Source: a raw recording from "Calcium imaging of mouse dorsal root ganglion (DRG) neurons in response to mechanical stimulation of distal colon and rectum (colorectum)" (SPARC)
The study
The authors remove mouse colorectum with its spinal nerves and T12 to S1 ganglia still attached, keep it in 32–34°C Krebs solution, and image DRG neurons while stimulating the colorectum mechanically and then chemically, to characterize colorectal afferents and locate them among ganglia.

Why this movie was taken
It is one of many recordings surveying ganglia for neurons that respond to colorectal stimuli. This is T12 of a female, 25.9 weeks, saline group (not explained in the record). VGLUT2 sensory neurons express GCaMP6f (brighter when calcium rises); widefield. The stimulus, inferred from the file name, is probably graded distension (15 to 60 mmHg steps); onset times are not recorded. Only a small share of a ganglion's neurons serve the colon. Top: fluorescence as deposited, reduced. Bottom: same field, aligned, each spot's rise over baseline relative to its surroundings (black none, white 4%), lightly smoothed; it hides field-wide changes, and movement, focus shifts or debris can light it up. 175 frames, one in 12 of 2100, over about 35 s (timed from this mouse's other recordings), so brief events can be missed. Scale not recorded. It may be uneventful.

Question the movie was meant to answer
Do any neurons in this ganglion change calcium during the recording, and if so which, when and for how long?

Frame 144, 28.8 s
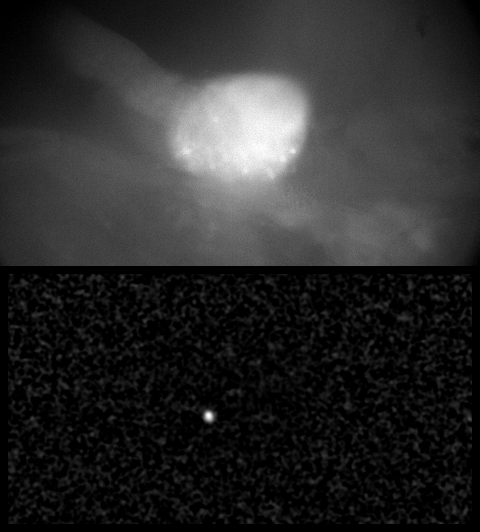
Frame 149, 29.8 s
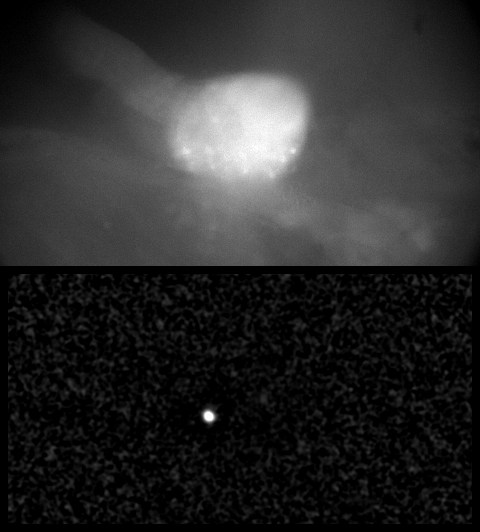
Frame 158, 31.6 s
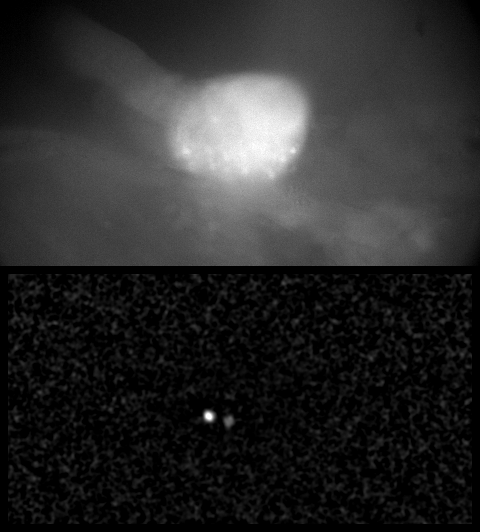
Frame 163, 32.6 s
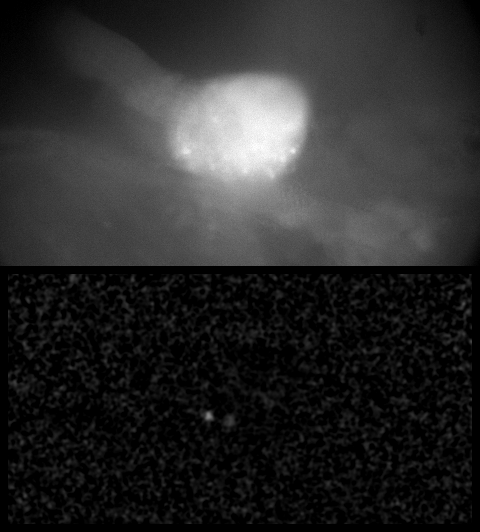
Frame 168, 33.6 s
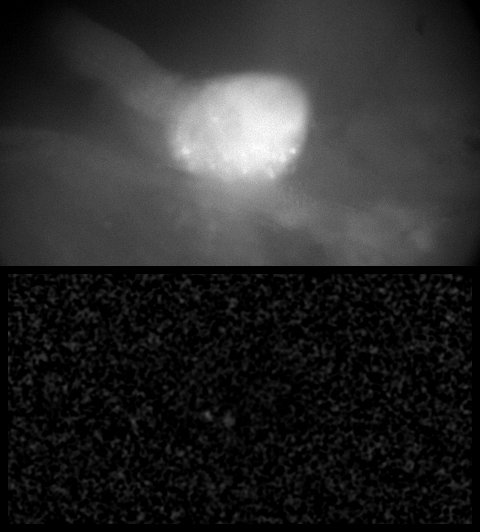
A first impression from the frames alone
One neuron switches from rest to a strong, multi-phase calcium load late in the recording. Seen: a compact soma-sized spot stands out from about 28.2 s and reaches the map's 4% ceiling by about 28.8-29.0 s. In the raw signal (earlier notes) it keeps climbing to nearly 10% at about 30.2 s, declines slowly, then falls faster from about 32 s. Its neighbours and the bright marginal somata do not follow, so movement is unlikely. Established: GCaMP6f peaks within a fraction of a second after a brief burst, so a two-second climb implies continued spike invasion. Inference: an abrupt start, a ramp, a slow sag and then a faster fall would suit an afferent crossing a high pressure threshold, firing through one step and then slowing. Its silence for the first 28 s would fit a late, high-pressure step, but spontaneous firing fits equally well without stimulus times.

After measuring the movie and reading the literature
Late calcium rise in one nerve cell
One nerve cell in a mouse ganglion brightened by about 10% for roughly five seconds near the end of one recording, and a weaker neighbour followed about 2.4 s later, but without the stimulus record we cannot say whether stretching the gut caused it.

What could not be tested comes first: this file has no pressure log, the cell is seen in focus in one trial only, and no recording is known to be stimulus-free. The cause of the event is therefore open. 

What is seen is firm. One neuron in the T12 ganglion, flat for 28 s, brightens from 28.16 s to about 10% at about 30.2 s, sags slowly until 31.4 s, falls twice as fast until 32.6 s, and shows a small bump at 34 s. The onset is the same in 4 of 4 measuring apertures. The spot stays in place, and 322 of 322 control spots change by 0.5% or less. It is present in the fluorescence itself, not only in the smoothed, clipped map; keeping one frame in 12 hides spikes but cannot make this rise. 

The first reader missed a second soma about 21 pixels away, which rises to 2.9% from about 30.6 s. Points at a similar distance stay near 0.1-0.5%, so it is not scattered light. 

The source group reports that these transients fade in 1-2 s and add up above 0.5 Hz. Continued firing is the likely meaning, by inference. 

The published protocol is four 5-s pressure steps. Another mouse's L5 ganglion moves in four such pulses, and this ganglion's slight sideways shift suggests the same rhythm, with a last pulse from about 24.9 to 29.8 s. The clock is weak: free fits pass a null test, but the independent L5 template misses significance (p 0.06 and 0.051), and the first pulse ends early. On it, the neuron starts about 3.3 s into the presumed highest step and peaks about when that ends. I first read the peak as falling after release; the interval (29.4-30.2 s) does not allow that. 

In the other T12 recording, one cell makes three similar episodes. One is under way before any movement and one spans a gap, but one starts close to a pulse. Two of three thus look unlocked, in one cell. Across 12 events in three movies, 5 begin inside a pulse on a shared clock covering 56% of the time, which decides nothing. 

I put ongoing firing at about 46% and a delayed high-threshold response at about 43%: close to a tie. The nearest paper opened, PMC7991386, already describes high-threshold afferents and summed transients. What is left as new is the timing of one event in one cell and one follower. This is a real but ordinary event, and a threshold should not be read from it without the stimulus log.

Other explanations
1) High-threshold distension afferent with a delayed response (about 43%). For: onset in inferred pulse 4, silence in pulses 1-3, peak near release. Against: 3.3 s latency; single trial; pressures unknown. 
2) Response to release or a slow colon contraction (about 7%). For: 1 cell, B, starts at 30.6 s, about 0.8 s after inferred release. Against: A starts about 1.6 s before it; contractions not measured. 
3) A drives B by coupling (about 3%): one pair, one event; untested. 
4) Movement, focus or debris (about 1%): fixed centroid, 322 of 322 controls flat. 
5) Non-neuronal calcium: unlikely, because GCaMP6f is VGLUT2-driven (record).

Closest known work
Nearest opened: PMC7991386, same preparation, sensor and steps, with HT-muscular neurons and summed transients. Left as new: only the timing of 1 event in 1 cell (late in the inferred last step, slow to fall) and 1 following neighbour. 
PMC6513768 (opened in part): same group, lumbosacral DRG, 791 neurons; transients decay in 1-2 s and summate above 0.5 Hz; T12 not studied. 
PMC11017743 (passages only): spontaneous calcium activity in mouse L4 DRG in vivo, GCaMP6s, inflammatory pain; same kind of ongoing activity, different nerve and state. 
PMC3791392 (search abstract only, not opened): stretch-activated firing in colonic afferent endings.

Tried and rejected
Movement or focus artefact: rejected. Halo as source of B: rejected. My claim that A peaks clearly after release: withdrawn. My claim that all three Lyr2 episodes are unlocked: narrowed to 2 of 3. Pulse-locking across cells: 12 events had onsets counted in a check in 7 cells of 3 movies, 5 inside a pulse of a shared clock that covers 56% of the time; 2 of the 7 outside (17.5 s in Lyr2, 11.3 s in L5) lie within 0.5 s of a pulse onset, so this count cannot decide. Lyr1 and Lyr2 as simultaneous planes: not supported (fast brightness correlation -0.02 at lag 0; brightness steps at different times), but left open. y-shift as a clock: rejected because it flips between two values. The pulse fit found the visible case (L5 y, R2 0.68), gave little in the shear movie (at most 0.10), and was weak in L2, a distension movie (at most 0.18). Literature searches on coupling and after-discharge gave nothing closer.

